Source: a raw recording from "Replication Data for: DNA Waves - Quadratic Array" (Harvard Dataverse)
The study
The authors drive solutions of purified, fluorescently stained DNA by pressure through a square array of fixed micropillars and film them. DNA length (1 to about 166 kbp), concentration, buffer and pressure vary between recordings. There are no cells or enzymes.

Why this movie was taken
It is one of a pressure series (25 to 500 mbar) with 5 kbp DNA at 422 ng/µL in 5x TE with beta-mercaptoethanol (inferred 3%). Nominal pressure here is 200 mbar; when it was switched on or off is unknown. Grey is DNA-bound dye (YOYO-1 per the paper); brightness roughly follows local DNA amount and illumination. Pillars (pitch about 18 µm) and channel walls are dark. Widefield, 10x, mid-array (inferred), about 1.60 µm/pixel (inferred). 225 consecutive raw frames, 101.7 ms apart, exposure 100 ms, 18.52 to 41.31 s of a 60 s recording. Flow direction along the channel is not recorded; fluid can pass several pillars between frames, and single molecules are not resolved. Contrast is fixed within this movie and not comparable with others. The excerpt was not chosen for what it shows and may be uneventful.

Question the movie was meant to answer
At this DNA length, concentration and pressure, is the fluorescence among the pillars uniform and steady, or does it vary in space or time, and if so how?

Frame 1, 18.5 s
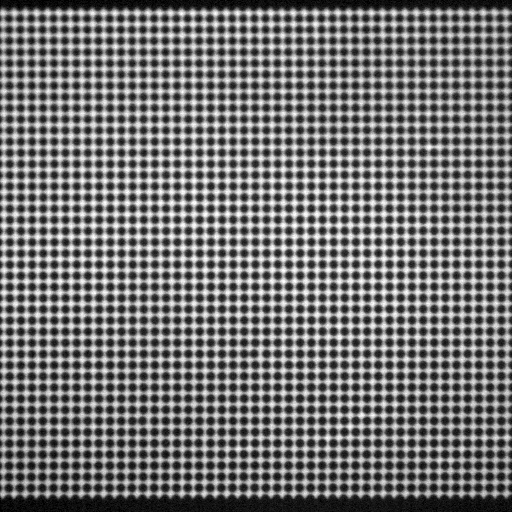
The system is a crowded solution of DNA coils pushed through a square lattice of fixed pillars. Each 5 kbp molecule is about 1.7 µm long if stretched (somewhat more with intercalated dye), but at rest thermal motion folds it into a coil of a few tenths of a micrometre, far smaller than the gaps. At 422 ng/µL such coils are close to the concentration where they begin to overlap, judging by values of roughly 400 to 500 ng/µL implied for 5 kbp DNA in related work (PMC9611613), so neighbours interact but are hardly entangled. Flow shears and stretches coils near pillars, while Brownian motion recoils them, probably within milliseconds to tens of milliseconds. In concentrated solutions of longer DNA in such arrays, flow produces device-scale waves of concentration and stretching (PMC10893274). The experiment asks whether 200 mbar does anything similar to such short DNA.

At this moment the stained DNA fills every gap from wall to wall, with no clump, diagonal band or wave. It is probably not perfectly even across the channel, though: compared with a recording of the same view at 25 mbar, a lane about nine pillar rows from one wall is some 8% dimmer than mid-channel, and another about five rows from the opposite wall is some 3% brighter. These faint lanes run parallel to the walls, as streams carried side by side would. By eye they are lost in the uneven illumination. The brighter spots where lattice lanes cross reflect the wider fluid space there. One frame cannot show whether the fluid is moving.

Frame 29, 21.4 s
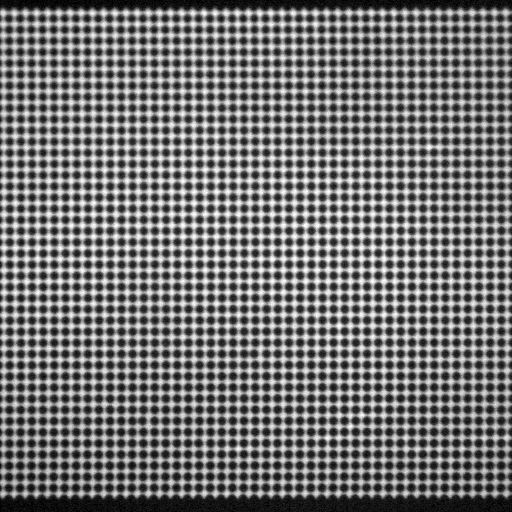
The DNA forms no wave, clump or travelling front over these 2.9 s, but its distribution across the channel shifts very slightly. A broad band about 16 pillar rows wide, lying some 9 to 25 rows from one wall, dims by about 0.1%, while a strip about three rows wide near the opposite wall brightens by about 0.2%. These changes are far too small to see by eye and run parallel to the walls. Pore-to-pore differences between frames behave as grain-level noise that neither persists nor moves along the channel.

A likely reading is that fluid runs along the channel as parallel streams that mix little, and that the DNA supply to some streams is drifting slowly. Slightly uneven staining or bleaching could also contribute. If so, the variation is passive and smooth, with no sign of elastic stress gathering DNA into dense and dilute regions. That remains inference, because neither flow speed nor stretching is measured. Fluctuations much faster than 100 ms or smaller than a pore remain untested.

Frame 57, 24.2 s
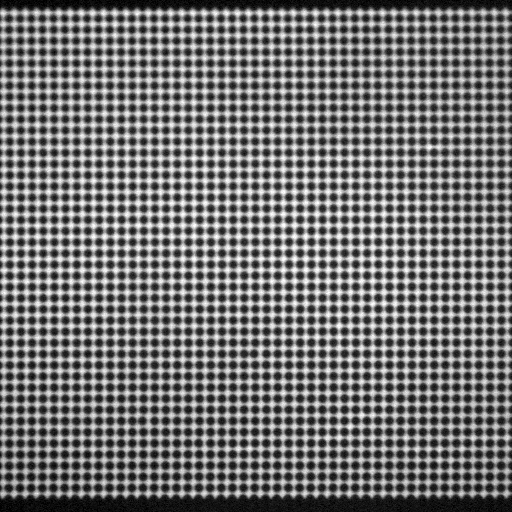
The DNA keeps shifting slowly between wall-parallel lanes, with no wave or pulse over these 2.8 s. The broad band dims by another 0.3%, while the narrow strip near the opposite wall rises by about 0.1%. The change is steady rather than oscillating, which suits a slow drift in what each stream carries better than a growing instability, although an instability with a longer onset is still possible.

One gap in the close-up is clearly brighter than its neighbours, by roughly 14%, and stays in place throughout. A freely carried clump should move if fluid is flowing, so this is probably DNA or dye held on a pillar or wall. An optical flaw is less likely, because the same gap is only about 5% brighter than its neighbours in the recording at 25 mbar. It leaves no detectable trail along its lane, so it does not noticeably alter the DNA passing it. The coils probably still relax between pillars, but these frames do not test that directly.

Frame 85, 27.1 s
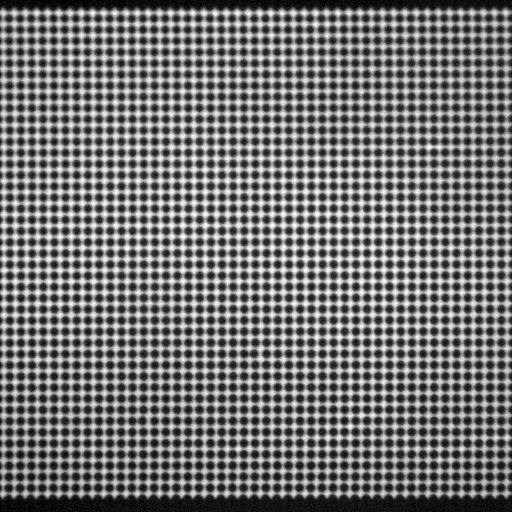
The DNA solution again shows no wave or travelling patch over these 2.9 s, while the broad band fades by a further 0.3%. By now it is about 0.7% dimmer than at the start, and the strip near the opposite wall is about 0.3% brighter. The pattern has no structure along the channel beyond the lattice repeat.

If the fluid passes several pillars per frame, as the background allows, it would cross this view of about 46 pillars in one or two seconds, and the 8.6 s watched so far would sample several fillings. The slow fading would then mean that successive fillings differ slightly from stream to stream. At that assumed speed I estimate shear of one to several hundred per second. Scaling published relaxation times of longer DNA down to 5 kbp gives a few to a few tens of milliseconds, so stretching could be weak or moderately strong. The quiet record suggests that whatever elastic stress builds up does not disturb the streams, but the estimate alone does not prove it.

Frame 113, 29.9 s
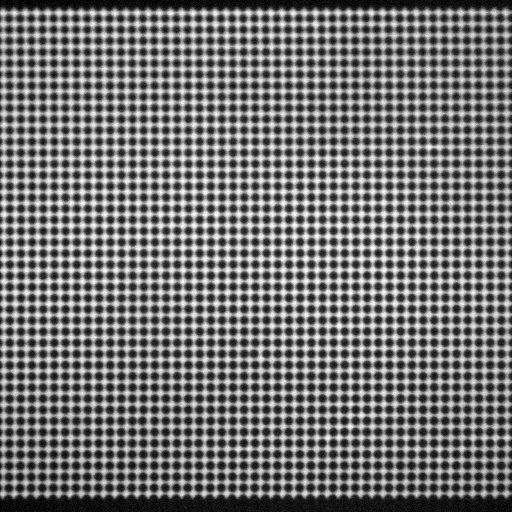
The DNA keeps its faint wall-parallel lanes over these 2.8 s, with no patch that passes from pore to pore. The broad band dims by about 0.2% and the strip near the opposite wall brightens by about 0.3%, so the difference between them has grown by about 1.5% since the start.

Diffusion can explain why such lanes survive. From other work, a 5 kbp coil in dilute solution diffuses at a few square micrometres per second, so by my estimate it would take tens of seconds to cross one pillar spacing, and far longer to cross a lane many pillars wide. Smooth flow through a regular lattice would carry neighbouring streams past this view long before they could blend. Diffusion is far too slow to change a lane along its whole 0.8 mm length together, so the drift itself is probably the best hint that fluid is moving along the channel. Its direction and speed cannot be read from these frames.

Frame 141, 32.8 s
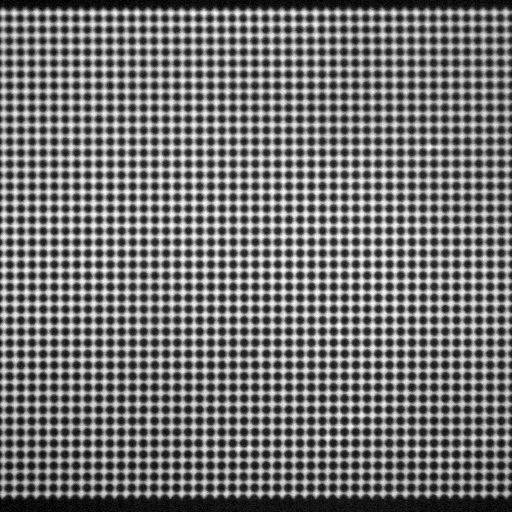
The DNA solution continues its slow drift over these 2.9 s. The broad band loses another 0.2%, the strip near the opposite wall gains about 0.1%, and no wave or moving patch appears. The quiet, gradual record now spans 14.3 s. Pillars gain no detectable bright rims, so any DNA sticking to them is generally too little to see.

Chain length probably matters most for the missing waves. In other work on dilute DNA, relaxation time rises roughly as length to the power 1.6 to 1.8, so by my estimate 166 kbp molecules would recoil several hundred times more slowly than these 5 kbp coils. At the same flow speed, the long chains could stay stretched from one pillar to the next and reach across gaps, while the short ones would recoil at least partly and are too short to span a pore. The absence of waves fits that expectation. The faint lanes do not need it, since streams of slightly different content would look the same with any solute.

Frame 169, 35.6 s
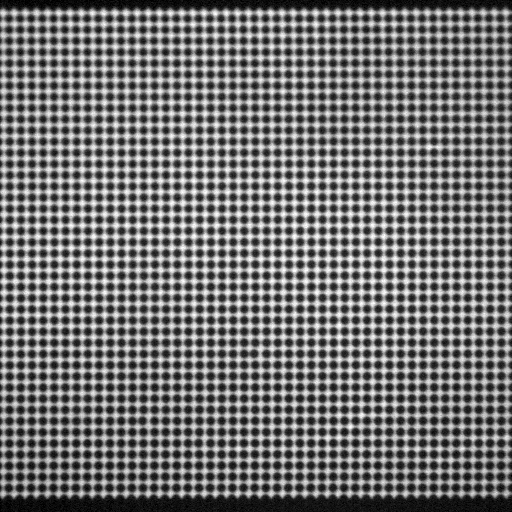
The DNA keeps drifting by lanes over these 2.8 s: the broad band dims by a further 0.3% and the strip near the opposite wall rises by about 0.1%, while pore-scale differences between frames stay at grain level. The slightly brighter gap stays fixed. The record now spans 17.1 s without a wave or clump.

The buffer gives the DNA little reason to gather by itself. 5x TE with 3% beta-mercaptoethanol has an ionic strength of about 44 mM (PMC9611613), enough to screen much of the repulsion between the charged backbones, but its EDTA binds divalent cations and no condensing agent is listed. From other work, DNA in such conditions stays dissolved rather than clumping. Spontaneous clumping would also give scattered spots, not straight lanes along the walls. The lanes are therefore more likely set by flow, either by uneven delivery upstream or by slow drift of molecules across the streams, and the movie cannot tell these apart.

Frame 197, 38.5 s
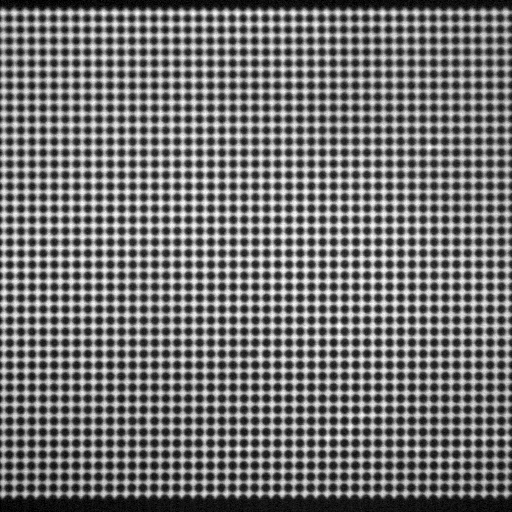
The DNA streams stay straight and steady over these 2.9 s, apart from the same slow drift: the broad band dims by about 0.25% and the strip near the opposite wall rises by about 0.1%. Nothing passes between pores, and the lanes show no detectable wavering from frame to frame.

Inertia is unlikely to disturb this system. At the speed assumed earlier, I estimate a Reynolds number of order 0.01 at the pillar scale, so viscosity would damp any eddies and the solvent alone would flow smoothly around each pillar. Only stress stored in stretched DNA could then plausibly drive waves or unsteady flow. The lanes act as a faint built-in tracer: large sideways swings of the streams should have made them waver, so such swings are probably absent. The 5 kbp coils therefore probably behave much like a simple viscous fluid at this pressure. Motion within single pores, or weak swings that leave the lanes in place, would not show.

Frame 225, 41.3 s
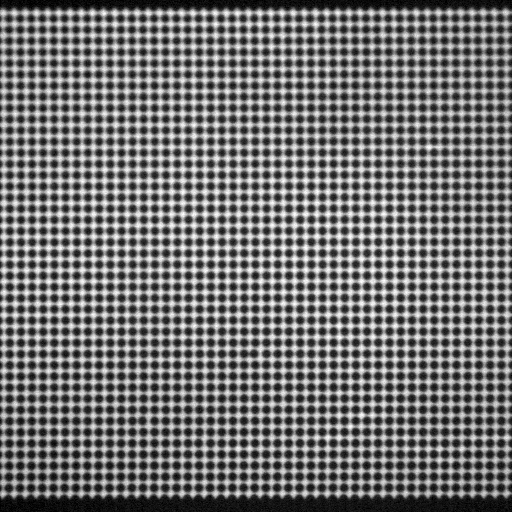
The DNA solution ends the excerpt without waves, but with slightly stronger lanes than it began with. Over the last 2.8 s the broad band dims by about 0.3% and the strip near the opposite wall hardly changes. The brighter gap stays fixed without a trail, which still suggests stuck material rather than DNA gathered by flow on a larger scale.

Over the full 22.8 s, then, the fluorescence is steady on short times but not perfectly uniform or constant. The broad band has lost about 1.9% and the strip has gained about 1.0%, both gradually and alike along the whole view, while the field as a whole dimmed by about 1%. The likeliest picture is smooth flow along the channel carrying streams whose DNA or dye content drifts slowly, with 5 kbp coils recoiling too fast, and being too short, to drive waves. That mechanism is inferred, because flow speed and stretching were not measured. Tracer beads would show the flow, and longer DNA at a matched speed would test whether slower recoil brings waves.

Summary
The system is a crowded solution of 5 kbp DNA among fixed pillars, nominally driven at 200 mbar. At rest, thermal motion folds each molecule into a coil of a few tenths of a micrometre, and at this concentration the coils are close to overlapping (PMC9611613). Flow around pillars should stretch them, and Brownian motion should recoil them, probably within milliseconds to tens of milliseconds. In concentrated solutions of longer DNA, flow through such arrays produces waves of concentration and stretching (PMC10893274).

Here no wave, travelling front or clump appears from 18.5 to 41.3 s. Instead the DNA signal lies in faint lanes parallel to the walls, several percent different from one another when compared with the same view at 25 mbar, and these lanes drift slowly. A band about 16 pillar rows wide dims steadily by about 1.9%, a three-row strip near the opposite wall brightens by about 1.0%, and both change alike along the whole view. This is probably smooth flow along the channel, carrying streams whose DNA or dye content changes slowly. Rapid recoil of short coils is the likeliest reason that no waves form, but neither stretching nor fluid speed was measured.

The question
At this length, concentration and pressure, fluorescence among the pillars is nearly, but not fully, uniform and steady. In space it varies by several percent in straight lanes along the channel, beside the lattice repeat, uneven illumination and one fixed brighter gap. In time it varies slowly and in one direction only, by one to two percent over 22.8 s. There is no cyclic or travelling variation: a moving pattern several pores wide with an amplitude of about 0.2% would have been detected.

The movie answers clearly for patterns several pores wide that outlast an exposure. Faster or finer variation is untested, as is the rest of the 60 s recording. The lanes suggest that fluid is moving, but its direction, speed and pressure timing remain unknown.

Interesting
First, the lanes seem to depend on pressure. At 25 mbar the view dims almost evenly by about 1.5%, whereas at 500 mbar lanes change by up to about 5% in one direction and 2% in the other. I am confident the lanes are there, but not of their cause: uneven delivery or staining upstream, slow migration of DNA across streams, or uneven bleaching could each contribute. Following the inlet, using a second inert dye, and repeating pressures in random order would help separate these.

Second, one gap stays brighter, by about 14% here, but by about 5% at 25 mbar and 17% at 500 mbar. That favours DNA or dye held on a pillar over an optical flaw, although whether it follows pressure or the order of the runs is unknown. Rinsing with dye-free buffer, then DNase, would test what it is.

Third, other pillars gain no detectable bright rims, so DNA adsorption probably stays small compared with the dissolved DNA. I am moderately sure, because blur and bright surrounding solution could hide a thin layer. Confocal imaging after a rinse, compared with longer DNA, would test whether chain length promotes retention.

